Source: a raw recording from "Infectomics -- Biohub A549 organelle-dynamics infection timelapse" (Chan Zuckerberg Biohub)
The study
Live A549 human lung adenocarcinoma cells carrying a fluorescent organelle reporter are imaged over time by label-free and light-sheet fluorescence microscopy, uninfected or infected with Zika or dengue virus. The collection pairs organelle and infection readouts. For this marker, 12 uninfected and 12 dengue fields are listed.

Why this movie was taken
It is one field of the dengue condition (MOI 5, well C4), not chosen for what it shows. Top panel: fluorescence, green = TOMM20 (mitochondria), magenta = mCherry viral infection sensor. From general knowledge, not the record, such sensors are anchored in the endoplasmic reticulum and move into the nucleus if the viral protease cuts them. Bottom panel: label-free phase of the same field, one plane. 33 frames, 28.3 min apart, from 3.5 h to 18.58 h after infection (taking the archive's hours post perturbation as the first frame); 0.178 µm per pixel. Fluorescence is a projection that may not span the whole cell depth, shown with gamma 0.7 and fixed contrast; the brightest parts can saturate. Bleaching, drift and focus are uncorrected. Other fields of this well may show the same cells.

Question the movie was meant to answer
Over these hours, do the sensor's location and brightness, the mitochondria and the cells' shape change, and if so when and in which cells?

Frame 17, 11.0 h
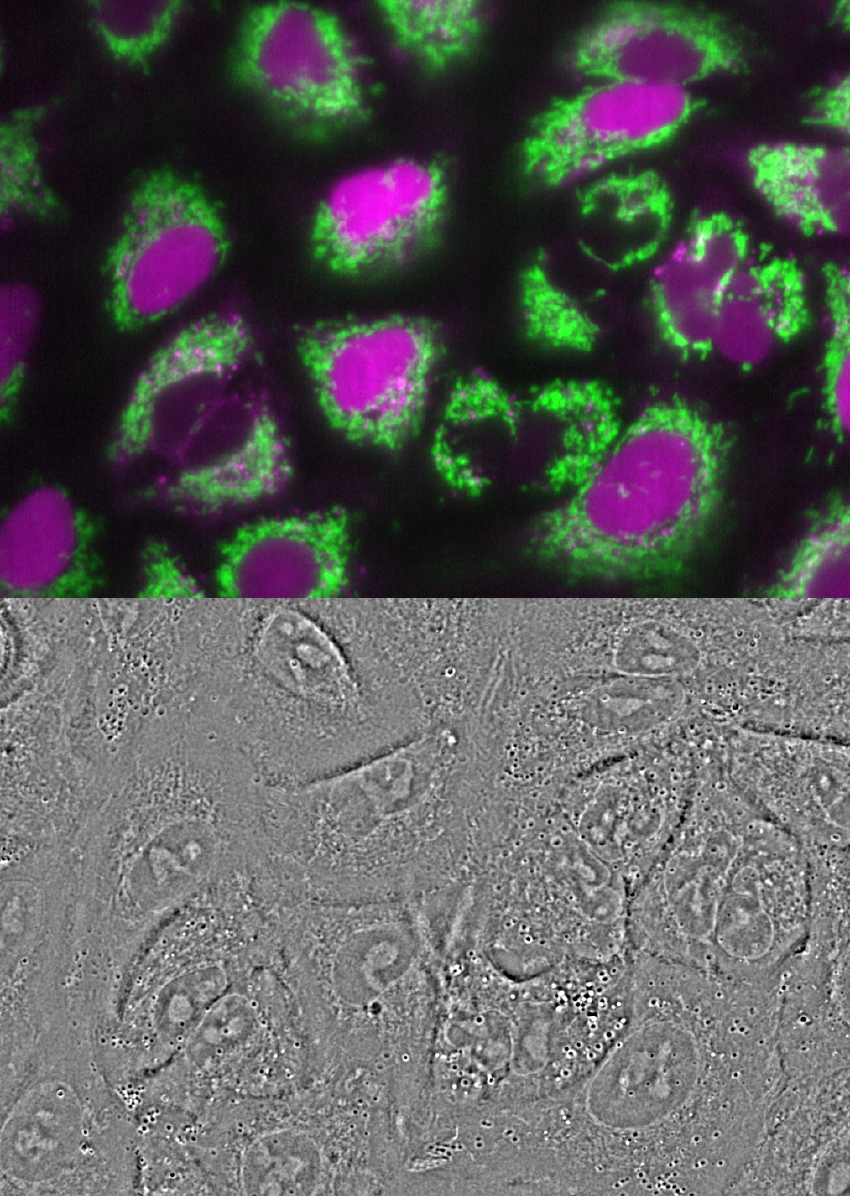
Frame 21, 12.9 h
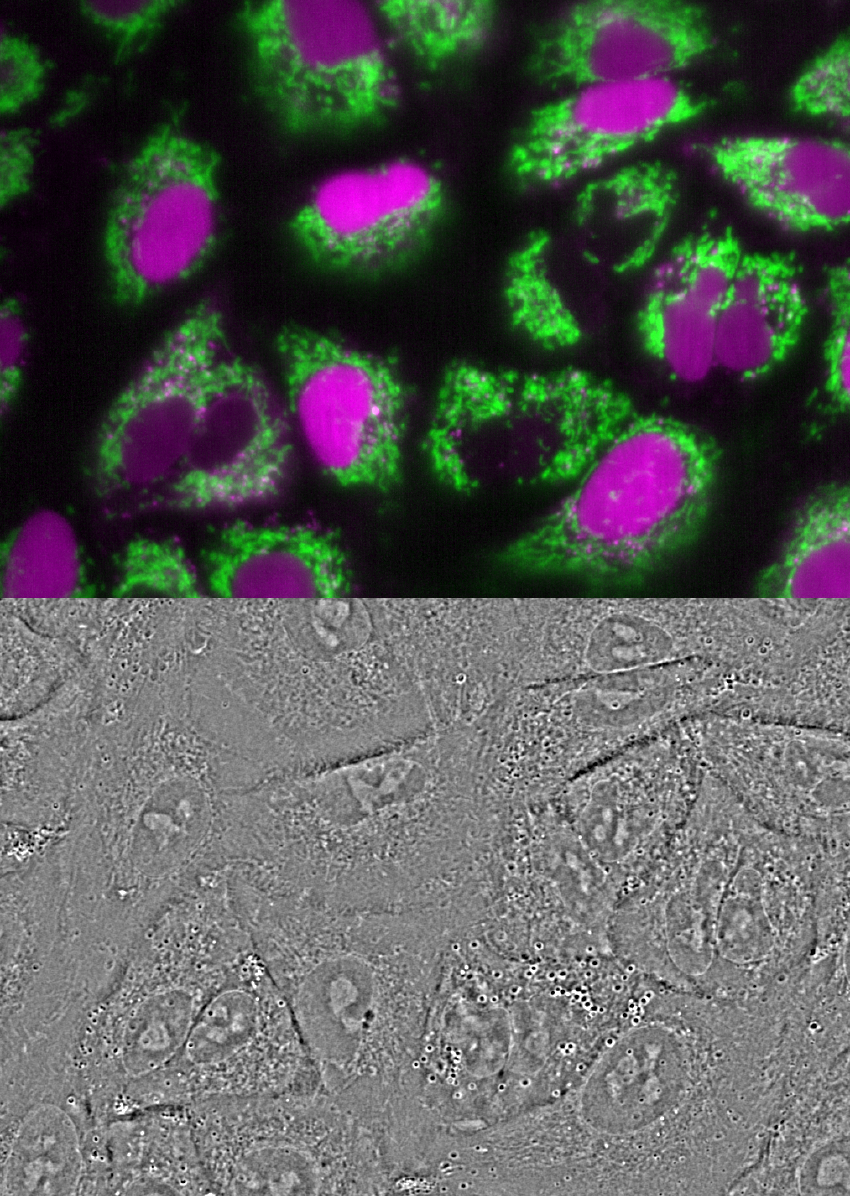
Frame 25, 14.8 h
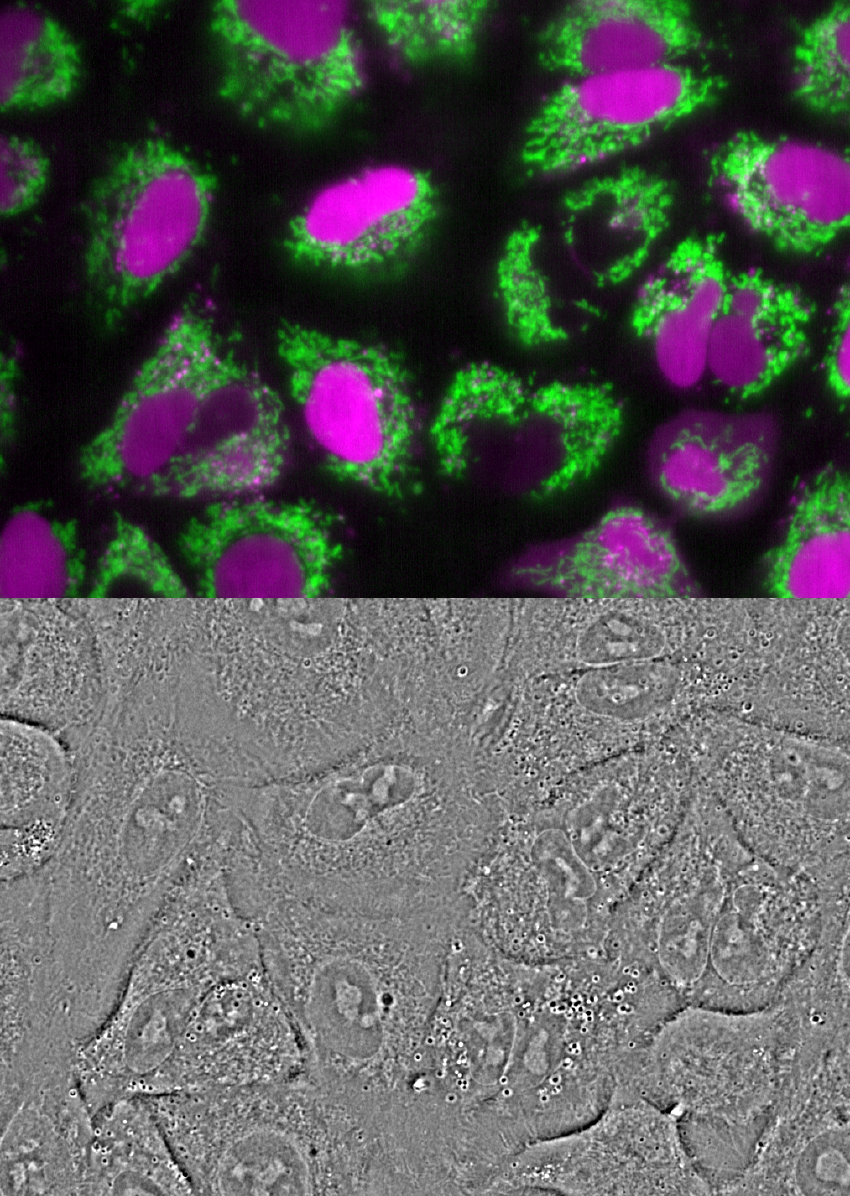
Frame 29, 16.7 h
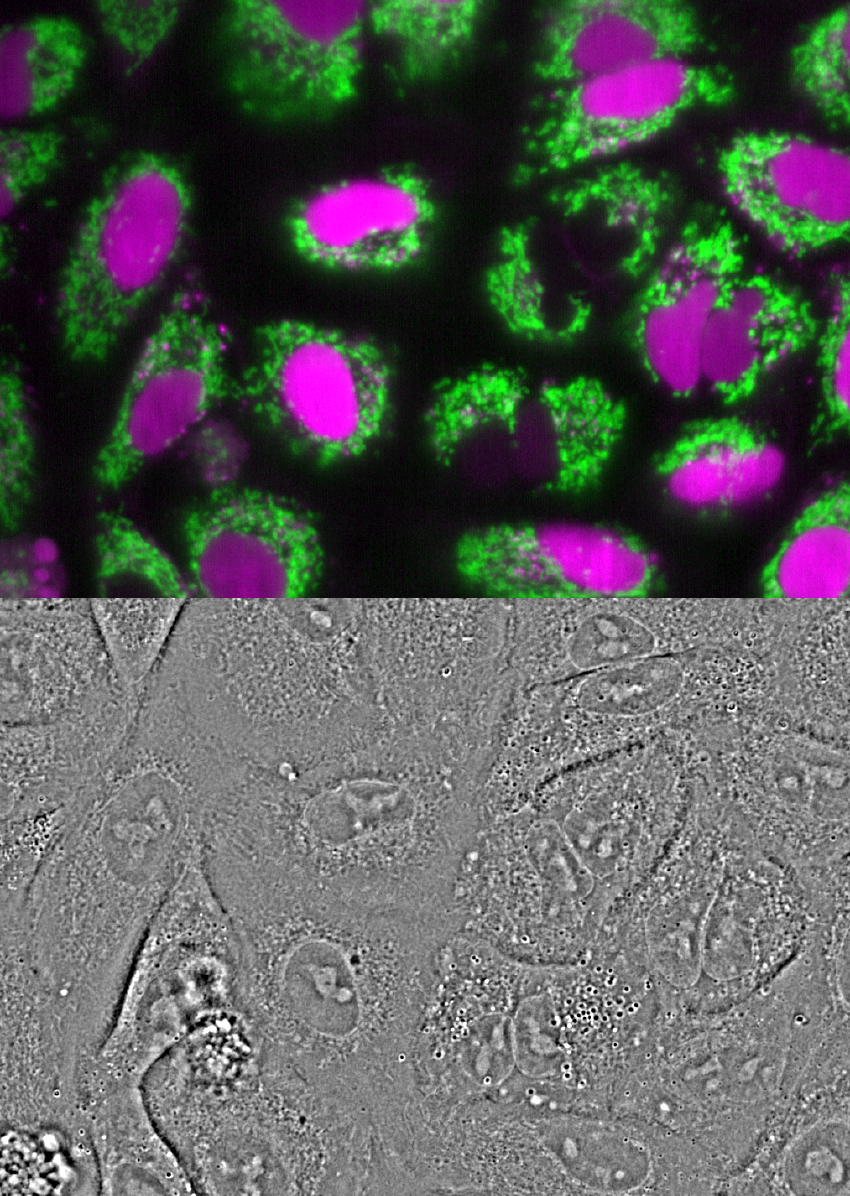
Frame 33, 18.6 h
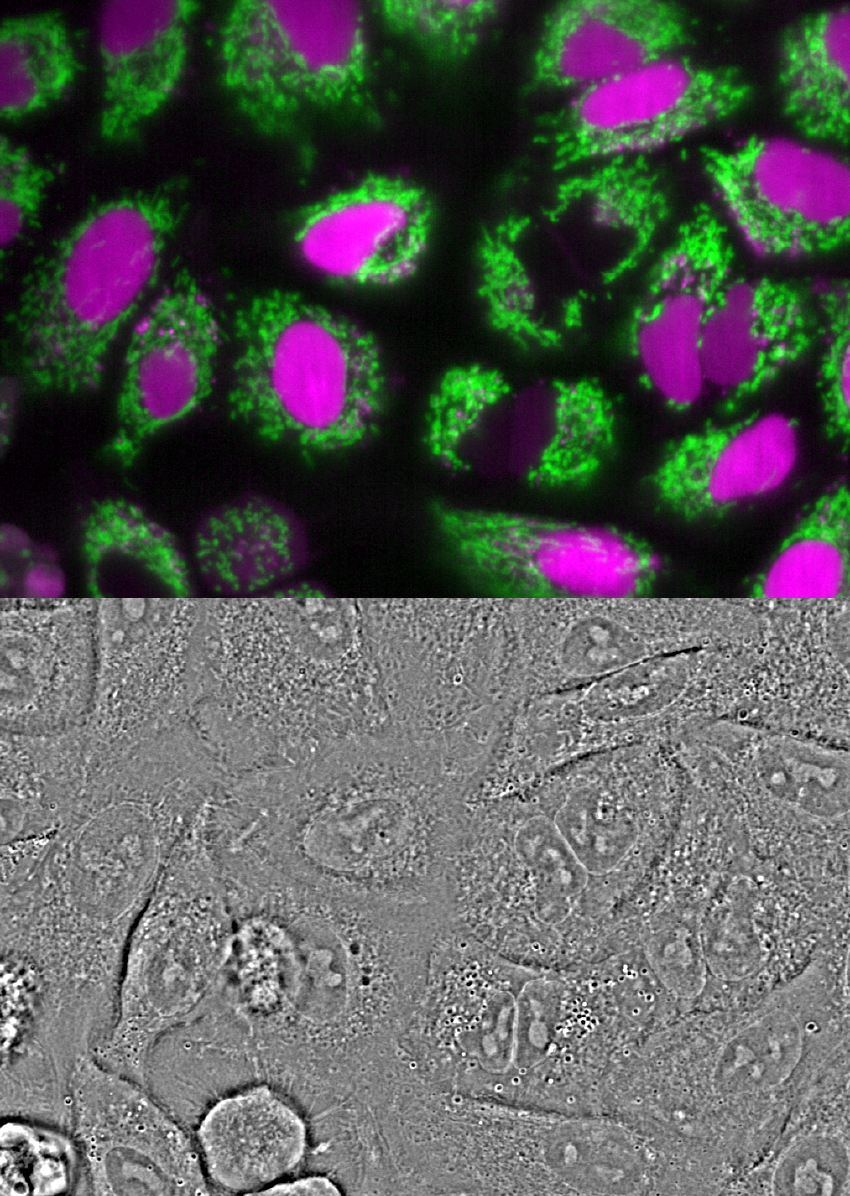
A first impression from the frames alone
A perinuclear hollow poor in sensor and mitochondria, ringed by mitochondria, progressively indents the brightest nucleus. Frames: from about 15.8 h a dark zone rimmed by TOMM20 presses into the nucleus, and the notch deepens to 18.6 h, after nuclear sensor has levelled off. It forms on the side where this cell's mitochondria and sensor were capped from the start. Established: orthoflaviviruses remodel ER near the nucleus. Inference: a replication or convoluted-membrane compartment depleted of uncut reporter, or an enlarged Golgi-centrosome cluster. The pre-existing cap favours keeping the ordinary explanation open.

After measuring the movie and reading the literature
Mitochondria-poor pocket beside a dented, dengue-positive nucleus
In one measured lung cell reporting dengue activity, a small pocket beside the nucleus loses mitochondria late in the movie while the nucleus is dented there, but the dent does not keep deepening, the pocket still contains sensor, and nothing shown here ties it to the virus.

The test that matters could not be run. Whether such dents and pockets are commoner in infected cells is unknown, because nuclear segmentation failed in uninfected fields and a shuffled-tile comparison was abandoned unscored. No viral, ER, Golgi or centrosome marker is present, so cause is untested.

What is seen comes from one measured cell. Its mitochondria are capped on one side of the nucleus from the first frames. Late on, a gap opens in that cap beside the nucleus. The TOMM20-poor area is 2-9 µm² until 14.8 h, 20 µm² at 17.2 h, 10 µm² at 18.1 h and 21.5 µm² at 18.6 h; the late rise appears at all six analysis settings. TOMM20 inside is about a third of the rim's. The nucleus is dented there, and phase fits the outline at 15.3-16.2 h but is ambiguous later.

Two parts of the first description fail. The dent peaks at about 1.0-1.3 µm at 15.8-17.2 h and is 0.6-0.8 µm at 18.6 h; the same nucleus had a similar notch on its opposite side at 12.5-14.3 h. The pocket holds sensor puncta and about as much red as the mitochondrial band, though nuclear glow contributes. The sensor 'plateau' cannot be judged because the display clips.

By eye, one of two other dengue fields of this well shows pockets in at least four cells, two of them sisters; the other does not obviously. In that field one nucleus is kidney-shaped at 7.3 h, before its sensor becomes nuclear, and the sisters show pockets soon after division. In two uninfected fields I saw no equally clear sensor-containing case, but one sensor-free cell is a possible counterexample. These were unblinded looks without totals.

The best explanation, inferred, is an ordinary juxtanuclear Golgi-centrosome and ER region that excludes mitochondria. A replication compartment is the main rival: Zika and dengue gather ER beside the nucleus, in Zika from about 16 h (PMC10754076), and Zika's forms around the centrosome (PMC13517270), so both may describe one region. Projection is a third possibility: the image may not span the cell, and mitochondria moving out of the projected slab, or the cell turning, could open or exaggerate the gap.

The record has no paper. What remains new is small: a mitochondrial rim around a pocket by a dented nucleus in one measured cell. Z-stacks, a nuclear label in uninfected cells, and dsRNA, NS4B, Golgi and centrosome staining would decide.

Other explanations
1. Dengue replication compartment or clustered ER, possibly with Golgi and centrosome in its core: about 27%. For: late growth in a sensor-positive cell; in Zika, perinuclear compartments rise from 16 h (PMC10754076). Against: no viral, dsRNA or ER marker; sensor not depleted; not obvious in field_C_4_002001, whose nuclei are also sensor-positive; in another cell the nuclear shape precedes sensor entry. It overlaps with the best explanation: Zika compartments form around the centrosome with Golgi attached.
2. Projection, focus or cell rotation: mitochondria moving above or below the projected slab, or the cap turning into it: about 15%. For: the archive's projection may not span the cell; mitochondria come to surround the nucleus only from about frames 27-30; the hollow area drops at frame 32; the phase edge is ambiguous at frames 30-33. Against: the phase edge fits the dent at frames 26-28. No z-stack is available, so this cannot be excluded.
3. Display saturation alone: about 3%. The hollow is measured in TOMM20 and the dent persists at three thresholds.

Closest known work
Nearest opened: PMC10754076 (passages). Live super-resolution imaging of Zika in ER-marked HeLa cells shows ER clusters converging into perinuclear main replication compartments of 50-300 µm², rising from 16 h; dengue is said to do the same (Fig. S2B-E by text; figures not seen). Same: perinuclear, late, growing. Differs: ER and viral markers there; the pocket here is about 20 µm². Left as new: only a description, in one measured cell, of a mitochondrial rim around a pocket beside a dented nucleus.
PMC13517270 (passages): Zika compartment toroidal, at the nuclear periphery, centrosome in its core, Golgi at its surface and/or core. Differs: Zika and NS3, glioma-derived cells; no mitochondrial or nuclear-dent result in the passages read.
PMC9640912 (passages): protease-released nuclear reporter plus ER marker; perinuclear ER signal rises with the reporter in dengue. No mitochondria imaged.
PMC10766649: SUN2 and flavivirus replication; the indentation words searched returned nothing relevant.
PMC8699624 (a check returned only references; abstract): toroidal Zika viroplasm organised by microtubule-organising centres.
PMC7290758 (abstract only): compact Golgi around the centrosome in G1.
PMC3447744 (abstract only): cytomegalovirus gives a kidney-shaped nucleus around a juxtanuclear body.

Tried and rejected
The key test, frequency and depth of dents in infected against uninfected cells, could not be made: automatic segmentation outlined background instead of nuclei in uninfected fields. A shuffled set of 48 TOMM20/phase tiles was abandoned without a formal score and without decoding tile identities, because nucleus and hollow usually merge into one TOMM20 hole; my earlier statement that it 'missed the known case' was too strong, since the key was never opened. One tile (18) looked as if it had a mitochondria-poor hole without a nucleus; its condition was not decoded. An earlier 36-tile sheet was too small. Backward tracking of the nucleus is unreliable before frame 9. 'Sensor-poor' and steady deepening were rejected by measurement. Uninfected comparison is by eye only.

